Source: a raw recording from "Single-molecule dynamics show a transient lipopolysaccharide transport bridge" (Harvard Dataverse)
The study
The authors film single dye-labelled subunits (LptA, B, C, D or E) of the machine that carries lipopolysaccharide from the inner to the outer membrane of bacteria (inferred to be live Escherichia coli). Other recordings test induced LptC variants, an LptC-LptA fusion or LpxC inhibition.

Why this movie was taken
It is one of many tracking recordings of individual subunits in untreated cells; here the subunit is LptA, which is periplasmic. Yellow to white is labelled LptA (tag and dye unknown) in TIRF, which lights only the cell side next to the coverslip. Blue is cell bodies from one inverted phase-contrast still taken about 49 s earlier and repeated in every frame, so it cannot show change and may be slightly offset. No stimulus is recorded. 150 frames, 0.10 s apart, 0 to 15.2 s, start of a 41 s recording; 30.7 µm crop chosen for many spots, 0.080 µm per pixel, lightly smoothed, static background subtracted, fixed contrast, no bleach or drift correction. Spots are diffraction-limited and can vanish by bleaching, blinking or leaving the lit zone; some may be dye on the glass. Brightness and spot counts cannot be compared between movies.

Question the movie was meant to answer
How do individual LptA molecules behave over time in untreated cells, and do they move or stay in place?

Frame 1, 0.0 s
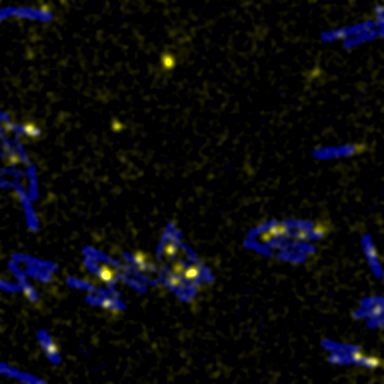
These rod-shaped bacteria, probably E. coli, must keep supplying lipopolysaccharide (LPS) to their outer membrane. From other work, the ATPase LptB2FG extracts LPS from the inner membrane and passes it through LptC to LptA. The β-jellyroll of LptA holds the lipid's acyl chains in a greasy groove that crosses the watery periplasm, and LptD/LptE inserts LPS into the outer leaflet. LptA has no membrane anchor of its own, so its motion should report its partners: docked at both ends of a bridge it should hardly move, attached only to the inner-membrane complex it should drift slowly, and free it should diffuse too fast to form a sharp spot at this frame rate.

In this first frame, labelled LptA forms discrete spots on or beside many of the cells, one to a few per cell, including within clusters and near some cell ends. Such compact spots suggest that at least some LptA is confined or slow, probably docked, while a freely diffusing pool could be hidden in the haze. The brightest spots may hold several molecules or overlapping ones. Two clear spots lie on bare glass, far from any cell, so stuck dye or protein can mimic immobile LptA. Whether the cell-associated molecules stay put needs later frames.

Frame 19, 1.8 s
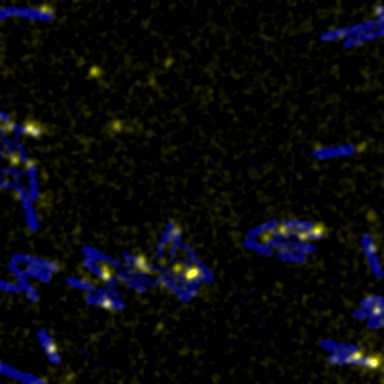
Several LptA molecules stay put. Bright spots in the central cluster, on the short rod below it and in the cells near the right edge remain within roughly 0.1 µm for 1.8 s. A typical inner-membrane protein would probably wander several tenths of a micrometre in that time, and free periplasmic LptA much farther. This favours LptA docked in a bridge held at both membranes, though the glass spots stay equally still, so immobility alone does not prove docking.

Other signals are short-lived. One central-cluster spot holds its position through 1.4 s and is gone by 1.5 s without visible drift, which suggests bleaching, blinking or rapid release. The brightest glass spot drops sharply between 1.0 and 1.1 s, showing that dye loss alone can do this. In a neighbouring cell, LptA signal flickers between two places about 0.7 µm apart, sometimes lit together, and at 1.8 s it is brightest where it began. Two held molecules blinking or docking in turn fit this better than one poorly confined LptA. A brief spot at a cell end around 1.2 s could be transient docking.

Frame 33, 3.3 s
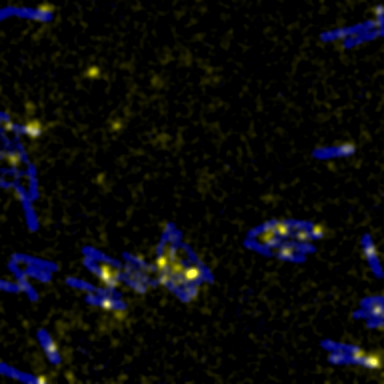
Most of the bright LptA spots are still in place after 3.3 s. Those in the central cluster, the short isolated rod below it and the paired cells at lower right barely shift, and four in the oval cluster keep their positions while their brightness varies. This strengthens the case for long-lived docking, probably in LPS bridges. Brightening in place could be dye blinking or LptA exchanging at one site.

Other LptA signals turn over. At the end of the bottom-left cell, LptA appears in a single frame between 2.3 and 2.5 s and then stays at one place and one brightness, as expected if a molecule were captured from a fast, blurred pool. A sharp spot also appears in the central cluster between 2.8 and 3.1 s and is in the same place at 3.3 s. The neighbouring cell's flickering signal is last clear at about 2.7 s. However, a spot also flashes on bare glass at 2.3 s, so sudden appearance is not proof of bridge assembly. On the isolated rod at right, faint signal beyond the end gives way to a brighter spot on the end at 3.3 s: perhaps mobile LptA, a new molecule or cell wobble.

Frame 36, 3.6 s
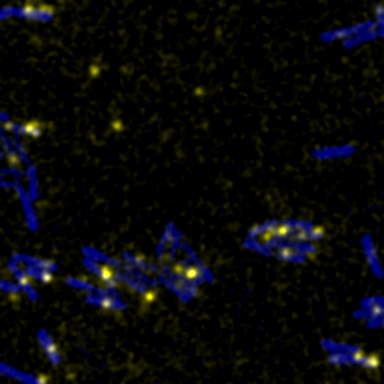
LptA shows both behaviours at once: a stable set stays docked while other molecules turn over within one or two frames. The brightest central-cluster molecule, the short rod below and the lower-right pair hold position. The brightest spot dims in place between 3.4 and 3.5 s, as if one of several dyes at that site went dark, supporting the earlier idea that it holds more than one label.

Three LptA signals vanish by 3.5 s: one on the left side of the central cluster, one on the rod at the right edge and one on the end of the isolated rod. None leaves a visible trail. Released LptA would probably spread about a micrometre through the periplasm in 0.1 s and blur away, so undocking and bleaching or blinking look alike here. New spots appear by 3.6 s, two in the lower-left cells and one just below the middle cells. They could be LptA captured by bridge partners, but this last one lies at the cells' edge and may be on glass. Later frames must show whether they stay.

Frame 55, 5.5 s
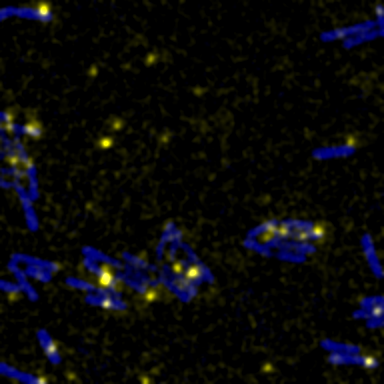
LptA in the lower-left cells may now show movement as well as docking. One of the two newcomers holds still from 3.6 to 4.4 s and fades at 4.5 s. At 4.6 to 4.7 s two weaker patches and haze lie over the neighbouring cell ends, as released LptA would give. From 5.0 to 5.4 s a signal shifts along a cell by up to 0.6 µm per frame, about 1.3 µm in all, ends as a sharp spot at the cell's end and has nearly vanished by 5.5 s. This could be one LptA moving between docking events, but several molecules lighting up in turn could imitate it. The other newcomer shows clearly only at 3.6 s.

The brightest central-cluster LptA and those on the short rod and the lowest middle cell hold position, consistent with docking at both membranes. The spot just below the middle cells also stays put for 1.9 s, though it could be on glass. Visitors at new sites in the middle and central cells between 3.9 and 5.2 s last only 0.1 to 0.5 s: brief captures, or blinking. At lower right, the inner LptA and the one at the very end are both lost by 4.1 s, leaving a site about 0.4 µm inward of the end.

By 5.4 s a second LptA lights up about half a micrometre from the bright middle-cell spot, and LptA reappears near the isolated rod's end. A bare-glass spot also brightens from about 4.7 s and persists, so arrival followed by immobility does not prove docking.

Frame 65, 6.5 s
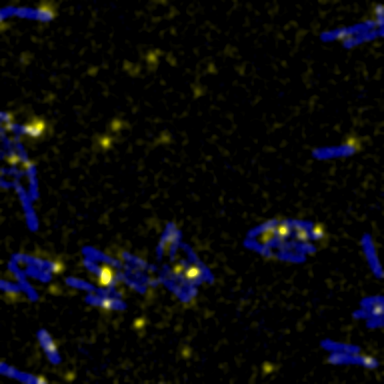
LptA may now show its mobile state directly. At 6.0 s a faint haze spreads over the middle cells, a sharp spot stands in the same area at 6.2 s, and by 6.3 s it is gone. That is what a fast periplasmic LptA, briefly caught by a partner, would look like, though one hazy frame could also be out-of-focus light or noise.

The docked set persists in the central cluster, the lowest middle cell and the short rod. The brightest middle-cell spot stays elongated, supporting a second LptA joining it close by. LptA also brightens and holds at the end of a lower-left cell, and from 5.7 s a new LptA stands in the upper part of the left-edge cluster.

The spot below the middle cells drops at 6.4 s, after nearly 3 s in place, to about a quarter of its brightness without moving. At the end of the top-left rod, LptA signal falls in one step at 5.9 s back to the level it has held since the start, so an extra label was there for less than a second while the first stayed. Blinking explains both as well as release. New glass spots at 6.2 to 6.3 s, one still there at 6.5 s, again show that arrival alone does not prove docking.

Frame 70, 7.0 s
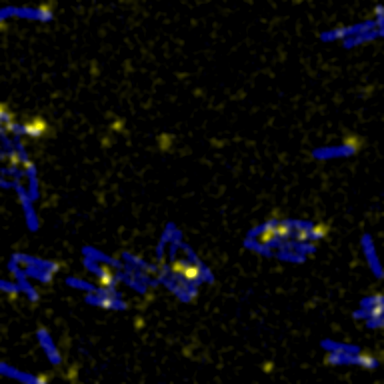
A long-lived LptA site loses one of its molecules in a single step. In the bright elongated middle-cell spot, the LptA present since the start goes dark between 6.9 and 7.0 s. The one that joined it at about 5.4 s, half a micrometre away, stays at unchanged brightness, with a weak neighbour just above. This supports the earlier idea of two or more LptA molecules at neighbouring sites: one left or its dye went dark while the rest stayed put. A glass spot fades over the same frames, so bleaching is at least as likely as release.

The short rod, long counted among the docked set, now loses its LptA. Its signal at mid-cell is gone by 6.6 s, reappears nearer the lower end at 6.7 to 6.8 s, and is lost by 7.0 s. This could be undocking followed by brief recapture, or a second molecule blinking on. At the lower-left cell's end, the spot weakens into a haze over the neighbouring cell ends at 6.8 s, as released LptA might.

Elsewhere the central and lowest middle-cell LptA stay docked, and the oval cluster's LptA varies in brightness without moving.

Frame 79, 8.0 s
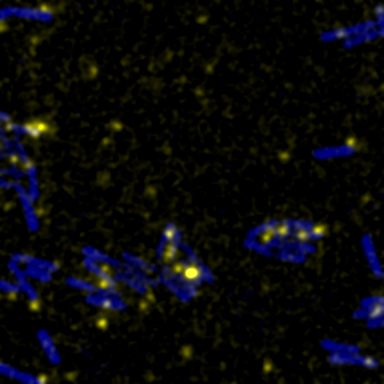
LptA in the middle cells shifts from a compact, docked-looking state to a weaker, spread one. The LptA that survived the step at 7.0 s keeps its place, with a tail toward its weak neighbour, through about 7.4 s. It then blurs along the cell, and by 7.7 to 8.0 s only two weak spots are left, the lower one at about half the earlier brightness and roughly 0.3 µm from the earlier place. The original LptA lost at 7.0 s does not return to its former brightness. The blur could be LptA released and recaptured nearby, but overlapping blinkers would look similar.

In the central cluster's upper cell, a sharp spot at the tip and a streak below it appear between 7.8 and 8.0 s. This may be mobile LptA sampled during one exposure, or several molecules captured at once.

The brightest central LptA and the lowest middle-cell LptA remain fixed, now for about 8 s, as expected of stable bridges. LptA at the isolated rod's end brightens briefly near 7.5 s and stays. A bare-glass spot vanishes by 7.5 s, so dye loss still competes with release.

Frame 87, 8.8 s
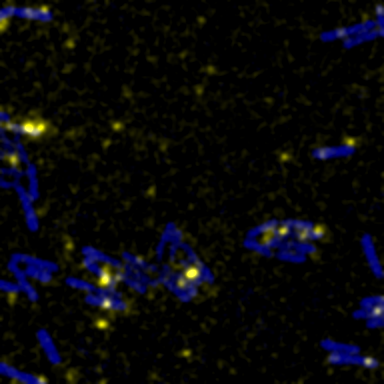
LptA in the middle cells returns to a bright, compact state at the place it held before 7.5 s. Its signal is weak and split through 8.3 s, brightens within one frame by 8.4 s and then holds to 8.8 s with a short upward tail. Recovery at the same place makes dye blinking of a held LptA more likely than the release and nearby recapture I suggested at 8.0 s, although new LptA docking at a persistent site would look the same.

A long-held LptA is now lost. The fainter spot beside the brightest central one, fixed since the start, goes dark at about 8.7 to 8.8 s without a trail, so a molecule held for over 8 s left or its dye bleached. The central cluster's tip spot holds still until 8.5 s, weakens at 8.7 s and is gone by 8.8 s, while the streak below it is lost by 8.4 s. The tip signal was therefore not a mobile molecule caught in one exposure, but probably LptA held for at least 0.5 s. LptA at the lower-left cell's end also fades in place by 8.4 s.

The brightest central and lowest middle-cell LptA remain docked. At 8.8 s faint LptA appears at the isolated rod's other end, too briefly to call docking.

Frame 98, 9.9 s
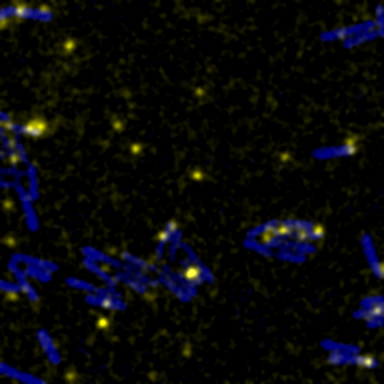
Near the tip of the central cluster's upper cell, LptA may pass from mobile to docked. Its signal is a faint haze at the tip at 9.0 s and a weak spot further down at 9.2 s. By 9.4 s a sharp spot lies roughly 0.4 µm to the side, at the cell's edge, and stays there through 9.9 s, when a second appears at the tip. One LptA sampling the periplasm before a partner caught it would look like this, but so would separate molecules lighting up in turn.

In the middle cells, the bright LptA goes dark in one step by 9.4 s, while its weak neighbour about 1 µm away stays at its earlier level. A visitor lights up beside them at 9.3 s only. Given the earlier recovery, this could be another dark spell rather than release. LptA at the end of the bottom-left cell, steady since about 2.4 s, also vanishes in one step at 9.0 s: one molecule held for about 6.5 s, then bleached or released. Another LptA beside the brightest central spot is bright at 8.9 to 9.0 s and gone by 9.2 s.

The brightest central LptA stays docked at nearly 10 s, and the LptA near the end of the lower-right pair brightens in place by 9.4 s. Spots on bare glass also arrive and vanish, one holding from 9.0 s onward, so half a second of stillness does not establish a bridge.

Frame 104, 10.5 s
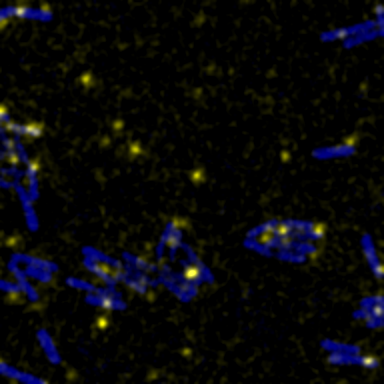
LptA continues to split between a fixed set and brief visitors. The side spot near the central cluster's tip, which I described as possibly passing from mobile to docked, lasts through 10.0 s and is gone by 10.1 s. At most, then, it was a hold of about 0.7 s, not a durable bridge.

On the short rod below the lower-left cells, LptA appears at one end at 10.0 s, stays through 10.2 s and vanishes by 10.3 s. In the middle cells, a spot visible at 10.3 to 10.4 s gives way to haze beside it at 10.5 s, as expected if a briefly caught LptA were released, though dye loss fits too. New LptA on the left-edge cluster's flank holds from 10.2 s.

The brightest central LptA remains docked. On bare glass, one signal dims, resharpens about 1 µm away for 0.3 s, then disappears as another lights up roughly 4 µm off. Loosely stuck dye or protein could hop like this, so jumps alone do not prove periplasmic movement.

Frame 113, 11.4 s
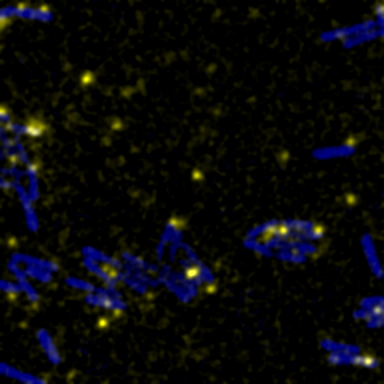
LptA at its oldest sites stays held while single signals come and go around it. The lowest middle-cell LptA has kept its place for over 11 s; its brightness fluctuates but shows no lasting step, so no further loss of label is evident there. The flank LptA on the left-edge cluster also holds, now 1.2 s after it arrived, with similar flicker. LptA at the end of the right-edge rod flickers and is gone by 11.1 s.

In the middle cells, the weak LptA that outlasted its bright neighbour gains a companion about 0.6 µm away at 11.2 to 11.3 s. The companion lies roughly 0.8 µm from where the bright LptA went dark at 9.4 s, so it is not that molecule recovering in place, but a brief capture or another label's blink. A new spot at the lower right tip of the central cluster appears at 11.1 s and persists, perhaps a fresh capture, though it sits at the cell's edge.

The brightest central LptA remains docked. On bare glass, an intense spot appears by 10.8 s, stays fixed, and vanishes by 11.4 s, so a brief, immobile stay needs no Lpt partner.

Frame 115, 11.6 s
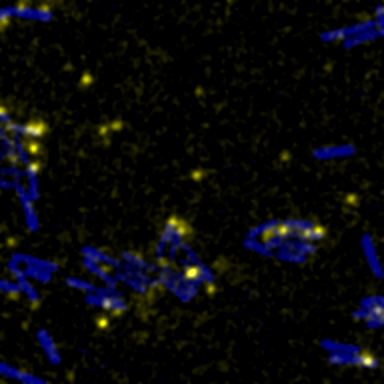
LptA binds, or lights up, at a new place on the left-edge cluster. A sharp spot absent at 11.4 s stands on its flank at 11.5 s and has not moved at 11.6 s. A molecule captured from the fast, blurred periplasmic pool would appear this abruptly, but so would a dye leaving a dark state, and two frames cannot show that a bridge has formed. At the central cluster's tip, the broad signal resolves by 11.6 s into two LptA spots about 1 µm apart, the upper one just beyond the cell outline.

Elsewhere LptA signal is lost without a trail: the companion in the middle cells is gone while its weak neighbour remains, and the spot at the isolated rod's end is lost by 11.5 s. The brightest central and the lowest middle-cell LptA stay docked. On bare glass, the intense spot that vanished by 11.4 s is back at 11.5 s in exactly the same place, at about half its brightness. A dye can therefore go dark and return with no cell present, which is the simplest rival to capture at the flank.

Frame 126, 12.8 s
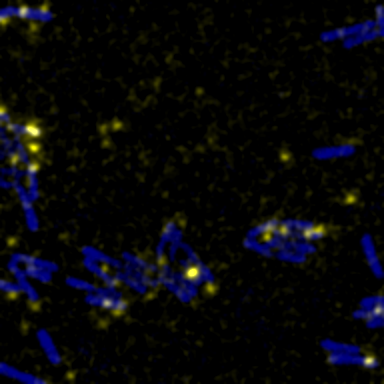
LptA near the tip of the central cluster's upper cell may be moving as well as blinking. The lower of its two signals shifts by 0.1 to 0.25 µm per frame from 11.7 s and lies about 0.5 µm farther from the tip by 12.5 s, while held LptA elsewhere stays within about 0.03 µm. That pace suits LptA attached only to the inner-membrane complex, which should drift instead of blurring away. The upper signal stays still until 12.0 s, so early on the whole tip was not simply swinging, unless that spot is on glass. By 12.2 s another spot stands about 0.5 µm from it and slides a further 0.3 µm by 12.5 s. Several held molecules lighting up in turn could also produce these shifts. By 12.8 s only faint haze remains.

On the left-edge cluster, the LptA that arrived at 11.5 s is still in place 1.3 s later. That makes stable capture more plausible, while the neighbouring LptA above it sharpens from a broad patch into one bright spot by 12.0 s. LptA on the top-left rod brightens by 12.5 s and holds.

The brightest central LptA remains docked, now for nearly 13 s. Two bare-glass spots vanish by 12.3 and 12.5 s, showing again that loss without a trail does not require undocking.

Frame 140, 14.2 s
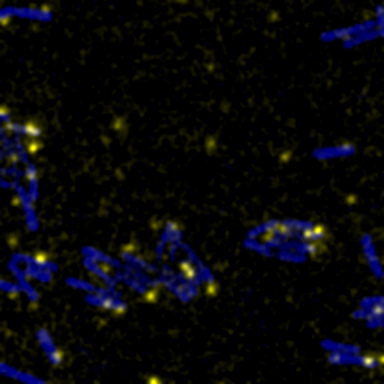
The most stable LptA site loses one of its molecules. The brightest central-cluster spot is intact at 13.5 s; at 13.6 s it falls in a single frame to roughly half, and its centre shifts by about 0.2 µm. This is what two LptA labels about 0.35 µm apart would give if one went dark or left while the other stayed at unchanged brightness. It supports the earlier idea of several labels at one site: one of them stays docked, the other does not. A spot about 0.6 µm away flashes for one frame at 14.2 s, too briefly to call recapture.

At the upper end of the middle cells, haze at 13.7 s becomes a compact spot that holds to 14.2 s, as mobile LptA captured by a partner would. The spot just below these cells, reduced to a faint glow since 6.4 s, jumps back by 14.1 s to its first brightness in the same place, within 0.05 µm, so its dye had probably dimmed while the molecule stayed, whether on a cell or on glass. LptA also appears on a lower-left cell by 13.9 s and stays, and on the short rod's end by 14.2 s.

The left-edge flank arrival still holds at 2.7 s, favouring lasting capture. The LptA below it is lost at its old place and a signal reappears lower. Bright glass spots also come and go here, so none of this proves docking.

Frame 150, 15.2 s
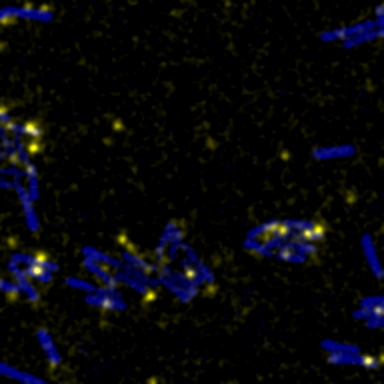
LptA again combines held molecules with brief visitors, and the central site shows both. The spot that flashed beside it at 14.2 s is gone in the next frame, while the surviving LptA of the brightest central site stays put to 15.2 s at steady brightness. That LptA has now kept one place for the whole movie.

The short rod's end LptA, which I listed as an arrival, is lost by 14.4 s; a brief signal farther up at 15.0 s is gone by 15.2 s. Two spots in the central cluster's upper cell show clearly only at 14.9 s, as short-lived captures or blinks would. A spot beside the lowest middle-cell LptA is lost by 14.9 s, while the lowest LptA itself remains.

On the lower-left cells, an LptA signal flashes at 14.4 to 14.5 s where one was held at 3.6 to 4.4 s. Another appears at 14.9 s about 0.9 µm away, where LptA flashed at 5.6 s, and holds beside its steady neighbour. Returns to the same places could mean re-used bridge sites, or dyes blinking. The left-edge flank LptA persists, now 3.7 s after arrival, in keeping with a stable bridge. At the upper end of the middle cells, haze resolves into two spots, but the outer lies beyond the cell outline and may be on glass. Several holds outlast free diffusion, yet dye loss still hides true release.

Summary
LPS reaches the outer membrane through a protein bridge. From other work, LptB2FG extracts it, LptC and LptA carry it across the periplasm, and LptD/LptE inserts it (PMC8727689). LptA has no membrane anchor, so a sharp, still LptA spot should mean that a partner holds it.

Here, LptA in the lowest middle cell, the right-edge cluster and much of the oval cluster kept its place from 0 to 15.2 s. The brightest central site held at least two labels: one was lost in a single step at 13.6 s, the other stayed. Other long holds also ended in single steps, on the short rod at 6.6 s, beside the brightest central spot at 8.7 s and at the bottom-left cell's end, held from about 2.4 to 9.0 s. The left-edge flank LptA arrived at 11.5 s and was still there 3.7 s later. Many visitors lasted 0.1 to 0.7 s. Possible movement appeared twice: along a lower-left cell at 5.0 to 5.4 s and near the central cluster's tip at 11.7 to 12.5 s.

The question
Most visible LptA stays in place. Over 0.6 s stretches, trackable spots on cells spread by about 0.05 µm, no more than spots on glass, and only about 5% exceeded 0.12 µm. In companion recordings of this set, that share was about 7% for LptA, 2% for outer-membrane LptD and 27% for inner-membrane LptB. Visible LptA thus behaves like the outer-membrane partner, as expected of a docked bridge. In another system, the inner-membrane protein TolA stops moving freely when a colicin bridge couples it to outer-membrane proteins (PMC5852019). A few LptA signals do seem to move, but separate molecules lighting up in turn are not excluded.

The movie cannot give the mobile fraction, because fast LptA would blur away, nor the bridge lifetime. After 13 abrupt losses on cells there was no average rise in nearby light; haze followed only two, both on the lower-left cells. Spots on glass also vanish in steps and hold as long, one for the whole movie.

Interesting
1. LptA signal returns to the same places: on lower-left cells at 3.6 and 14.4 s and at 5.6 and 14.9 s, and in the middle cells at 4.2 and 9.3 s. Fixed bridge sites might be re-used, but blinking is at least as likely: a glass spot came back in place at 11.5 s after one dark frame. Compare dark times in fixed cells and with a different dye.

2. Several fixed LptA sites lie close together, notably in the oval cluster. Bridges might form where LptD is clustered; other work finds LptD in islands and porins immobile (PMC11912417). Confidence is low, since cells are crowded and TIRF sees only one side. Two-colour imaging of LptA with LptD would test it.

3. The tip signal at 11.7 to 12.5 s moves in steps of 0.1 to 0.25 µm per frame, slow enough for LptA bound only to the inner-membrane complex. Confidence is low, because shuffling the frames of that region gives similar tracks fairly often. Track LptA together with LptB, and use LptA mutants unable to bind LptD, which should drift like LptB.

